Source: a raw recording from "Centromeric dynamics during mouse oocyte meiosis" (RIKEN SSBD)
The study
A collection of confocal time-lapses of mouse oocytes on SUMO, PIAS ligases, Sgo2 and PP2A at centromeres, and on centromeric cohesion.

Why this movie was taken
It is one of several recordings of oocytes expressing mNeonGreen-PIAS1(dn), the dominant-negative C350S form of this SUMO ligase. The same set includes oocytes expressing mNeonGreen-CENP-C, probably for comparison, though the record does not say so. Green is the PIAS1(dn) fusion; magenta is H2B-mCherry (chromosomes). There is a single fluorescence panel, without transmitted light: a maximum projection of 10 planes 2.7 µm apart, so depth is lost and objects may overlap. The field is 30 µm (0.068 µm per pixel). There are 45 frames, about 20.1 min apart, from 0 to 882.4 min; quick events can fall between frames. The stage at the first frame is not recorded, and no treatment time is given. Jumps of the whole field are probably the microscope re-centring on the chromosomes. Images are smoothed, with gamma 0.8 and one fixed contrast per channel; a weak channel can show mostly background. Bleaching is uncorrected. The recording was not chosen for what it shows and may be uneventful.

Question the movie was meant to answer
In an oocyte expressing dominant-negative PIAS1, where is the fusion protein, and how do the chromosomes behave over time in meiosis?

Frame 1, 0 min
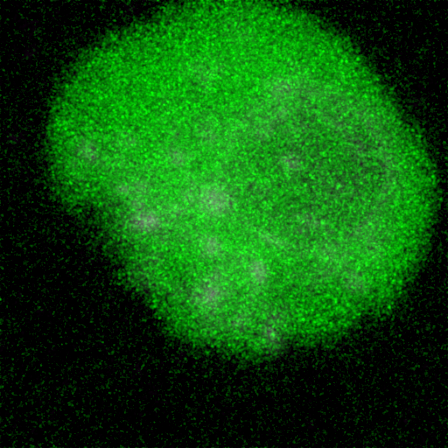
The system is a mouse oocyte, a cell that waits for a long time in prophase of meiosis I with its chromosomes inside a large nucleus, the germinal vesicle. When the arrest is released, Cdk1 activity rises, the nuclear envelope breaks down, and the chromosomes condense and attach to a spindle. Cohesin is then cut along the arms to separate homologues, while Sgo2-PP2A protects it at centromeres until meiosis II. PIAS1 is a SUMO E3 ligase. The C350S mutation disables its catalytic RING-type domain, so the fusion should compete with the native ligases, and the experiment asks where it sits and whether the chromosomes still behave normally.

The oocyte is still in prophase. The PIAS1(dn) fusion fills a compartment about 25 µm across with a fairly sharp border, far smaller than a whole oocyte (about 80 µm) but right for a germinal vesicle, and it is almost absent from the surrounding cytoplasm, so the envelope is still holding it in. A rounded zone of slightly weaker signal is the nucleolus, because H2B outlines it as a ring about 11 µm across. Such a perinucleolar heterochromatin rim marks mouse oocytes nearing readiness to resume meiosis (PMC11503394). Other H2B patches lie outside the rim, so not all chromatin has gathered there, and none is condensed into bivalents; the densest may be pericentromeric heterochromatin. The indented outline may mean the envelope is already deforming, but one frame cannot show that.

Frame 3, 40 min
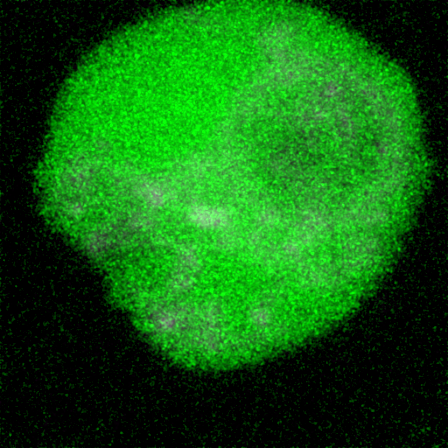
The oocyte is still in prophase, with a germinal vesicle whose envelope holds its barrier but not a fixed shape. PIAS1(dn) stays confined to the nucleus and the cytoplasm stays dark, so the envelope has not ruptured. Its outline, however, changes from frame to frame: at 20 min it is notched on two sides, and by 40 min one indentation remains prominent. This supports a deformable envelope, as raised earlier, although nuclear rotation or a shift in focus could contribute. In other mouse oocytes, actin and microtubules push on the nucleus and make it undulate, including before breakdown, so the notches alone do not date entry into meiosis.

The fusion is brighter by 40 min, probably because newly made protein is still being imported. The weaker, nucleolus-like zone persists. H2B patches have moved and some look clearer, but they remain diffuse, with no separate bivalents, so condensation is at most beginning. PIAS1(dn) shows no distinct centromere-like foci above the nucleoplasmic pool.

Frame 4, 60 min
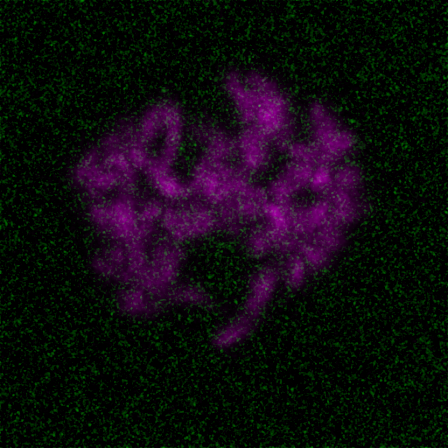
The germinal vesicle has broken down: within one 20-min interval the oocyte has left prophase arrest and resumed meiosis I. PIAS1(dn) has lost its nuclear confinement, leaving no nuclear border and a faint haze across the field, including former cytoplasm that was darker at 40 min. Cdk1-driven disassembly of pores and lamina probably opened the envelope. Spreading from a 25 µm nucleus into an 80 µm cell would dilute the fusion about 30-fold, so the drop needs no degradation, although some cannot be excluded.

H2B now marks thick threads, loops and rods, including one long curved arm, so the chromosomes are condensing, though most overlap too much to count bivalents. They still span about 19 µm, close to the old nuclear volume, so spindle forces have not yet gathered them. Losing the bright nuclear pool also makes H2B easier to see. Even unmasked, the chromosomes show no clear centromeric PIAS1(dn) foci; any faint enrichment along them is near noise.

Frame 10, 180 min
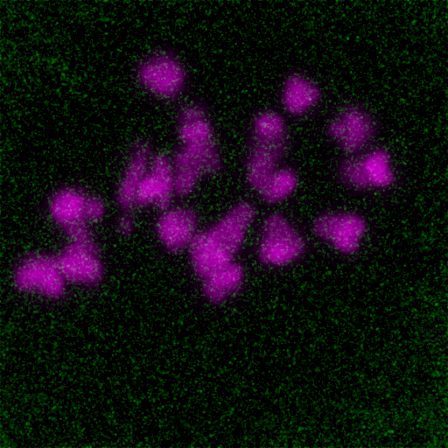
The oocyte has moved into prometaphase I: its chromosomes have condensed and individualised, but have not congressed. By 80-100 min the loose threads have shortened into thicker, brighter H2B bodies, and by 180 min many stand apart as compact lumps, presumably bivalents. Condensin-driven compaction is the probable cause. Overlap prevents checking for the expected 20.

The bodies rearrange between frames, suggesting that microtubules are moving them, though the spindle is unlabelled. After 140 min the group lengthens along one axis, from about 22 to 27 µm, and narrows across it. A bipolar spindle elongating from a microtubule ball could do this, but so could rotation of the group. In other mouse oocytes, scattered bivalents are common about two hours after breakdown, so this is not evidence of a PIAS1(dn) defect.

PIAS1(dn) gives weak, grainy signal over the chromosomes but no distinct paired centromeric foci. From 140 min the surrounding haze is only about 0.6 times as strong beside the chromosomes as 8-14 µm away, possibly because the spindle region and the organelles gathered around it exclude some fusion.

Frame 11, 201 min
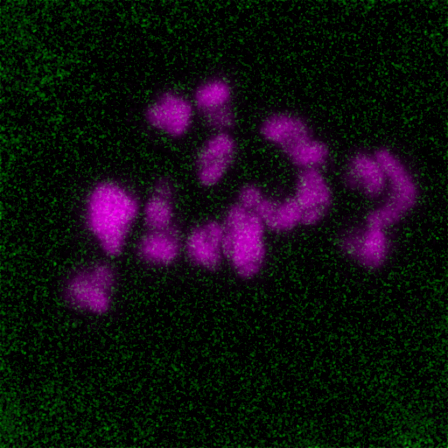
The oocyte remains in prometaphase I, about 2.5 hours after envelope breakdown, and is still rearranging its bivalents rather than aligning them. The H2B bodies have changed neighbours so much in 20 min that most cannot be traced individually. The group's span has shrunk from about 27 to 24 µm, so the earlier lengthening has not continued, and no plate has formed. Microtubules are probably pushing and pulling on chromosome arms and kinetochores; in other mouse oocytes, stable end-on attachments take hours to build.

Several bodies now line up in curved chains around emptier spaces. In normal oocytes chromosomes can form a belt around the young spindle, but projected overlap could produce these arcs too. One isolated body, about 3.5 µm long, has two lobes and a paler middle, as expected of homologues still joined by chiasmata.

PIAS1(dn) still shows no centromere-like foci, and its haze remains weakest around the chromosomes.

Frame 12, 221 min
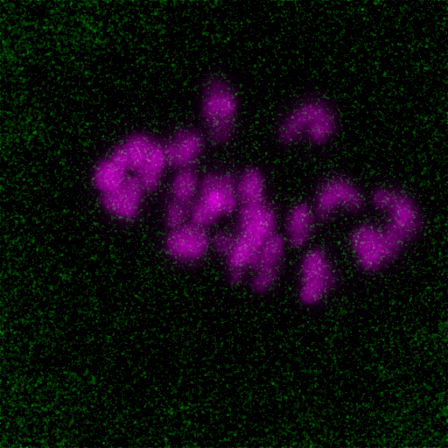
The oocyte is still in prometaphase I, nearly three hours after envelope breakdown, and its bivalents are still changing places without forming a plate. The H2B group has shortened a little further, from about 24 to 22 µm, with its width near 15 µm. The outlying body at one end is no longer separate, and more bodies now overlap in the middle. Microtubule forces may be starting to draw the bivalents inward, but a turn of the group in depth would look similar, so this is not yet congression.

At one end, where a dense lump lay at 201 min, H2B now outlines a ring nearly 6 µm long around a small gap. A bivalent with two chiasmata can be ring-shaped, but this one is large and lobed, so it is more likely several bivalents side by side. A hooked group persists at the opposite end.

The H2B bodies show no clear sign of homologue separation. PIAS1(dn) is unchanged, with no centromere-like foci.

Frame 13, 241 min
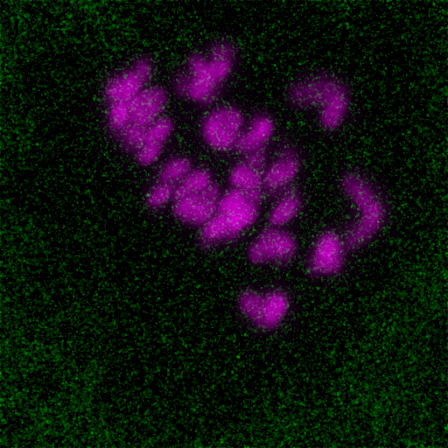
The oocyte is still in prometaphase I, about three hours after envelope breakdown, and its bivalents remain spread out, though many now seem to share an orientation. Several H2B rods in and beside the middle tilt the same way, roughly across the group's long axis. Homologous kinetochores beginning to be pulled toward opposite poles could produce this, with the long axis then following a broad, unfinished plate rather than the spindle. The spindle is unlabelled, so rotation or chance alignment remains possible.

The group has become shorter and rounder, about 20 µm across, but one two-lobed body lies well apart, so not all bivalents are moving inward. The ring has opened into several adjacent rods, supporting the earlier reading of neighbouring bivalents. The hook has loosened into a compact body beside a thin arc over 5 µm long, either an extended bivalent or two end to end.

No homologue separation is evident, and PIAS1(dn) still lacks centromere-like foci.

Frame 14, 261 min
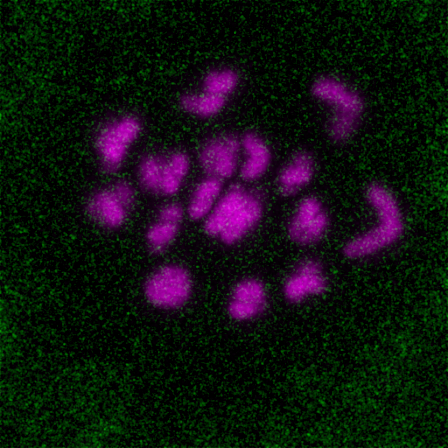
The oocyte remains in prometaphase I, about 3.4 hours after envelope breakdown, and its bivalents have spread apart rather than packed into a plate. The dense side group has broken into separate bodies, so roughly 16 H2B bodies can now be told apart. The large central one probably holds several bivalents, so the count fits about 20 intact pairs and gives no sign of widespread separation into univalents.

Bodies now encircle a central cluster, and the group is about 21 by 17 µm. This could be a broad belt seen obliquely along a tilted spindle, but projection cannot settle it. The shared tilt is less consistent, weakening the earlier plate reading.

The thin arc persists as a continuous V, about 6.5 µm along its length, after its compact neighbour moved away. This favours one extended bivalent, perhaps bent at a chiasma, over two touching end to end. PIAS1(dn) still forms no centromere-like foci.

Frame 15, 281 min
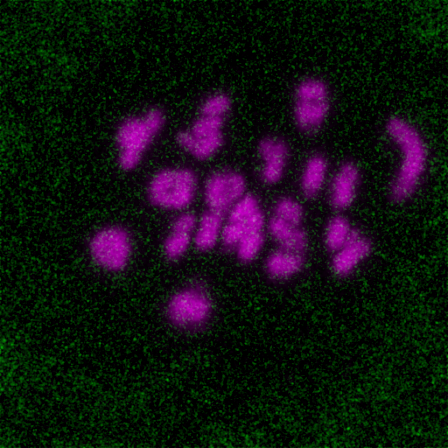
The oocyte is still in prometaphase I, about 3.7 hours after envelope breakdown, and several bivalents again share an orientation, though they have not congressed. At least five H2B rods now tilt steeply, side by side, across the group's long axis. This revives the idea that homologous kinetochores are being pulled toward opposite poles along that tilt. Outlying bodies keep the group about 22 by 17 µm, and some rotation of the whole group is possible.

The large central body now looks like two elongated bodies side by side, supporting overlap. About 18 bodies can be distinguished, consistent with 20 bivalents that are still joined.

An extended arc at one edge is probably the former V: it is almost as long, but its bend has opened. It lies roughly parallel to the rods and curves around the group, as expected of a flexible bivalent stretched along the spindle surface, although its identity is uncertain after such a move. PIAS1(dn) still shows no centromere-like foci.

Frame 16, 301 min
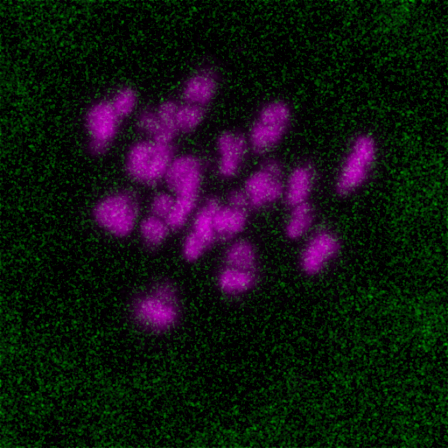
The oocyte is still in prometaphase I, about four hours after envelope breakdown, but its bivalents have exchanged places much less than in earlier intervals. Most bodies can be matched across the 20 min with nearly the same neighbours, unlike at 201 min. Attachments may be starting to hold them along the spindle, although two frames could simply catch a quiet spell.

The bodies at the arc's end have moved inward, shortening the group from about 22 to 19.5 µm while its width stays near 18 µm, so no plate has formed. Many rods share an oblique tilt, and the group seems to have turned slightly as a unit. This fits homologous kinetochores pulled along a common spindle axis, still unlabelled.

The outlying arc is now a straight rod about 4 µm long, down from about 6 µm. Its bivalent may have recoiled as tension fell, or tilted in depth. The double central body has separated further, confirming overlap. There is no clear homologue separation, and PIAS1(dn) still forms no centromere-like foci.

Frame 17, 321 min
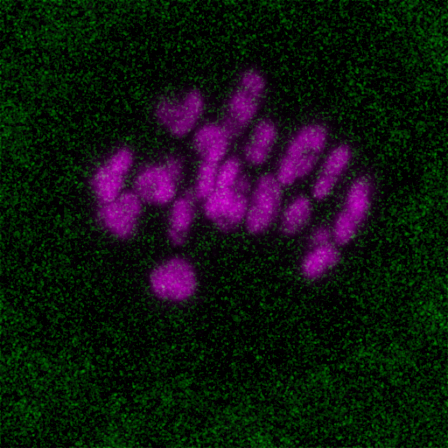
The oocyte is still in prometaphase I, about 4.3 hours after envelope breakdown, but more of its bivalents now point along one axis. At least eight H2B rods share a steep tilt, and those on one side stand as a staggered row of parallel bars, several 4-5 µm long. This strengthens the idea that homologous kinetochores are being pulled toward opposite poles along the tilt, stretching pairs still joined by chiasmata. The spindle is unlabelled, so this is not proof of biorientation.

The group has narrowed from about 18 to 16 µm, roughly along the tilt, while its length stays near 19 µm. Bivalents may be drawing toward a broad equator, but their staggering leaves no plate. A rounded body still lies apart and a V-shaped one sits at the opposite edge, perhaps not yet bioriented or seen differently in projection. Central bodies have changed neighbours, so the calm at 301 min was at least partly temporary.

No homologue separation is evident, and PIAS1(dn) still forms no centromere-like foci.

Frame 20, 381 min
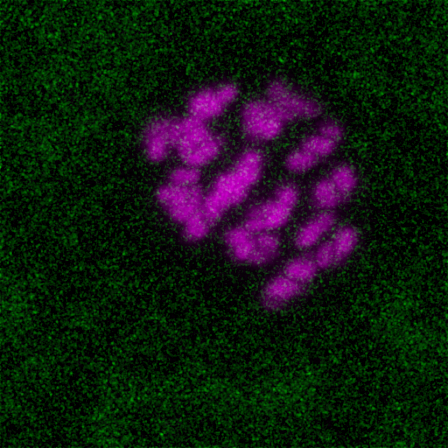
The oocyte is still in prometaphase I, about 5.4 hours after envelope breakdown, but it has drawn its bivalents into a more compact group. At 341 min two rounded bodies lay outside; one remained apart at 361 min and none by 381 min. The group is now about 16 by 13 µm, down from about 19 µm in its longest direction. Most of this gathering occurred between 341 and 361 min, probably as kinetochore attachments and plus-end-directed motors moved outliers inward. Bivalents also change neighbours less than before, as expected if more of them are held by stable attachments.

The parallel H2B rods stood steepest at 341 min, then turned together by about 30°. Keeping a common tilt while turning suggests that the whole spindle rotated with its attached bivalents, which strengthens the biorientation reading, though the spindle is unlabelled. The rods remain staggered along the tilt, so there is still no tight plate, and several keep two lobes, as expected of joined homologues.

This timing is not clearly abnormal for mouse oocytes. PIAS1(dn) still forms no centromere-like foci.

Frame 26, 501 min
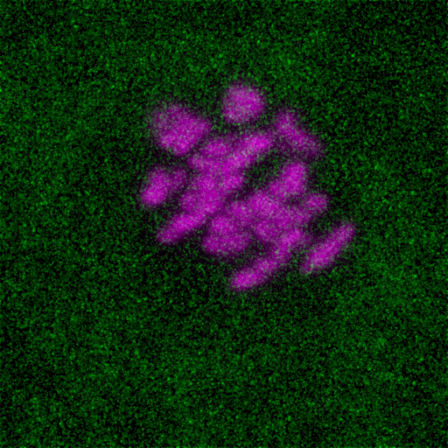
The oocyte is still in meiosis I, about 7.4 hours after envelope breakdown, and has organised its bivalents into a broad, rough metaphase-like band without yet separating homologues. By 461 min the main H2B mass was about 16 µm long and 10 µm across, with nearly all its rods parallel and lying across the band. This supports homologous kinetochores under tension toward opposite poles. The rods steepened together by 401-421 min, then swung back, again as if the unlabelled spindle carried them. One rod at the band's edge has stood apart since 421 min but kept the common tilt, so it is probably bioriented too.

Alignment is incomplete: two rounded bodies persist at one end, perhaps bivalents seen end-on, and by 501 min another body lies almost crosswise and the band has loosened. Anaphase I began 7-9 hours after breakdown in one live-imaging study (PMC6168559), so this is not clearly delayed.

The PIAS1(dn) haze has brightened, perhaps from continued synthesis, and the weaker zone around the bivalents has shrunk: haze beside them was about 0.6 times the distant level at 401 min but nearly equal by 501 min, leaving weaker signal only over the chromosomes themselves. Fusion may be entering the spindle region, or the assembly may have turned in depth. Centromere-like foci are still absent.

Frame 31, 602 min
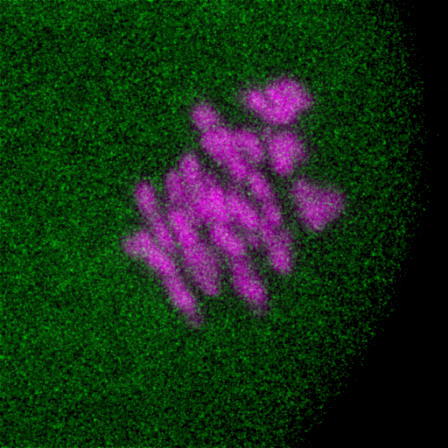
The oocyte is still in meiosis I, about 9 hours after envelope breakdown, and its bivalents have turned as one assembly while the cell edge has come into view. Parallel H2B rods rotated steadily through roughly 100°, and the rounded bodies at one end travelled around with them, strong support for an unlabelled spindle that carries the bivalents. The cortex appeared by 582 min and now lies about 5 µm from the nearest chromosome. This fits actin-driven migration of the spindle before polar body extrusion, although a roll or drift of the oocyte is possible.

Several rods now measure about 7 µm, and some looked about 8 µm long from 541 min, against 4-5 µm earlier. Tension may be stretching bivalents whose homologues are still joined, but some may be neighbours end to end. A CENP-C oocyte of the same set, recorded before it divided, has bivalents of about 6-8 µm between their centromeres, so such lengths are not abnormal. No gap divides H2B into two sets, so anaphase is not evident, and three bodies remain off the main band.

PIAS1(dn) haze stops at the cell edge, confirming a cytoplasmic pool, still without centromere-like foci. The weaker zone over the chromosomes, still present at 521 min, was gone by 562 min.

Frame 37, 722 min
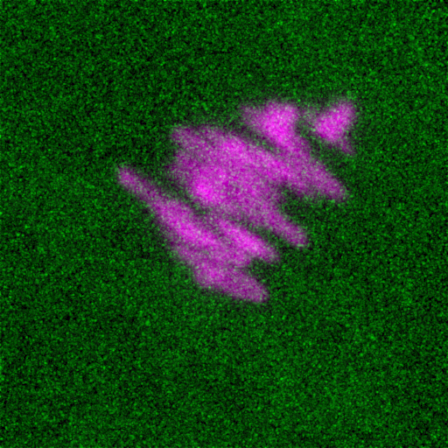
The oocyte is still in meiosis I, about 11 hours after envelope breakdown, with its bivalents under what looks like strong poleward pull but no separation into two H2B sets. From 682 min the rods merge into broader bands, and by 722 min many end in tapered tips that point both ways along the shared axis. Mouse centromeres lie near chromosome ends, so kinetochore tension probably draws out these tips. Very early anaphase or overlap of tilted bivalents could look similar. The earlier rotation has reversed: the rods stopped turning at about 622 min and have since swung back by about 30°, apparently with the unlabelled spindle.

Some rounded bodies at one end have joined the band, while a triangular one stays apart. Anaphase I is now late: it began 7-9 hours after breakdown in one live-imaging study (PMC6168559), and three other oocytes of this set expressing the same fusion divided after about 7-8 hours. Unaligned bivalents sustaining checkpoint signalling or imaging stress could contribute; PIAS1(dn) alone is a weaker explanation.

The cortex withdrew to at least 8 µm from the chromosomes by 642 min and was out of view by 722 min, so the approach at 602 min was not sustained migration, and oocyte roll or drift becomes more plausible. PIAS1(dn) still forms no centromere-like foci.

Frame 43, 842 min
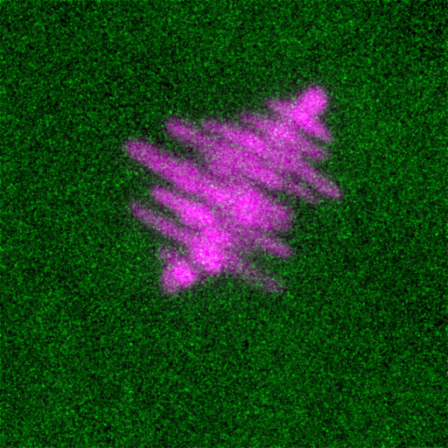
The oocyte is still in meiosis I, about 13 hours after envelope breakdown, holding its bivalents under bipolar tension without separating homologues. Two hours on, H2B remains one connected band, so the tapered tips at 722 min were not early anaphase. Many rods still lie parallel and extend on both sides of the band, with brighter middles and thinner, paler ends, as expected if chiasmata hold the homologues while kinetochores draw out the centromeric ends.

Congression improved but did not hold. The triangular body joined the band's end by about 800 min, and at 822 min the band was roughly 17 by 9 µm, close to a plate. By 842 min its rods were staggered again over about 14 µm, and compact bodies lay at both ends.

Most normal mouse oocytes would have divided by now, so anaphase I is delayed or blocked in this cell. Persistent checkpoint signalling, failed cohesin cleavage or imaging stress could cause it. PIAS1(dn) is not sufficient on its own, since three other oocytes expressing it divided, and one CENP-C oocyte of the same set also stayed undivided for over 13 hours. The fusion still forms no centromere-like foci.

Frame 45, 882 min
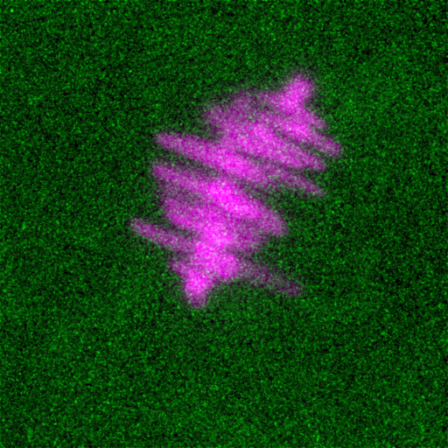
The oocyte ends the movie still in meiosis I, almost 14 hours after envelope breakdown, with its bivalents under bipolar tension but not separated. H2B remains one connected band about 17 µm long, whose rods keep brighter middles and thin, paler ends pointing both ways. The band's long axis swung by about 15° while the rods turned only about 5°, so the bivalents mainly shifted along the spindle rather than turning with it. Alignment improved modestly: the rods' stagger shrank from about 14 to 12 µm, and the compact body at one end now merges with its neighbours. Given the earlier reversals, this may not last.

The oocyte clearly condensed and largely bioriented its bivalents, yet never entered anaphase I. Sustained checkpoint signalling or uncut arm cohesin could explain this, and imaging stress remains possible. Three other oocytes expressing PIAS1(dn) divided about 7-8 hours after breakdown, and a CENP-C oocyte also stalled, so the block looks like variation between cells rather than a consistent effect of the fusion. The fusion was concentrated in the nucleus before breakdown and diffuse in the cytoplasm afterwards. It never formed visible centromeric foci, although CENP-C shows bright ones in its oocytes; weak binding could still be hidden by the haze and noise.

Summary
The oocyte leaves prophase arrest, condenses its bivalents and uses a spindle (unlabelled here) to pull homologous centromeres apart against chiasmata and arm cohesion. At 0-40 min, PIAS1(dn) filled a deformable germinal vesicle about 25 µm across, with an H2B rim around the nucleolus. The envelope broke down between 40 and 60 min: the fusion dispersed and H2B marked condensing threads. By 180 min many compact bivalents stood apart, and until about 341 min they kept changing neighbours, while rods increasingly shared a tilt, consistent with gradual biorientation. The oocyte gathered outliers at 341-381 min and formed a rough metaphase-like band by 461 min. The whole assembly turned by roughly 100° from 501 to 602 min, then swung back about 30° by 722 min. Rods lengthened from about 541 min, and by 722 min thin tips pointed both ways, probably centromeric ends under tension. Alignment improved and slipped repeatedly. At 882 min, almost 14 hours after breakdown, H2B was still one connected band, without anaphase I or a visible polar body.

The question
Mostly answered for this cell. PIAS1(dn) was nuclear before breakdown (0-40 min), weaker in the nucleolus, then diffuse in the cytoplasm (60-882 min). It formed no visible centromeric foci, where CENP-C in comparison oocytes gives bright ones; weak binding could be lost in noise and haze. The bivalents individualised (180-281 min), became largely parallel (321-501 min) and stretched (from about 541 min), but did not separate. Normal anaphase I began at 7-9 hours in one study (PMC6168559), so this cell was delayed or blocked. PIAS1(dn) alone does not explain it: three other oocytes expressing it divided about 7-8 hours after breakdown, one CENP-C oocyte divided, and another CENP-C oocyte also stayed undivided for over 13 hours. Checkpoint signalling from unaligned bivalents, uncut cohesin or imaging stress are alternatives; more oocytes are needed to compare rates. Centromeric cohesion in meiosis II was not tested.

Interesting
1. Bivalents lengthened from rods of about 4-5 µm (321 min) to about 7-8 µm from 541 min, before division was overdue. This is probably normal stretching by the spindle, since CENP-C oocyte L5, which later divided, has bivalents of 6-8 µm between centromeres. I am fairly sure of the stretching, less of individual lengths, because neighbours overlap. Labelling CENP-C and Rec8, then depolymerising microtubules to see whether bivalents recoil, would test it.

2. Bivalents turned as one assembly (501-622 min), then partly reversed, as the cortex came near and withdrew. I am confident of both turns, but not whether spindle or whole oocyte moved. Labelled microtubules and cortex, with actin inhibition, would separate these.

3. PIAS1(dn) haze beside the chromosomes was only about half the distant level (140-401 min), evened out around them by 501 min, and over them by 562 min, while the whole haze brightened about sixfold. Three other PIAS1(dn) oocytes show little or no such zone, so it is not a fixed property of the fusion; spindle and organelle layout or depth may differ. Comparing single planes with free mNeonGreen and spindle and organelle markers, with and without translation inhibition, would test these ideas.

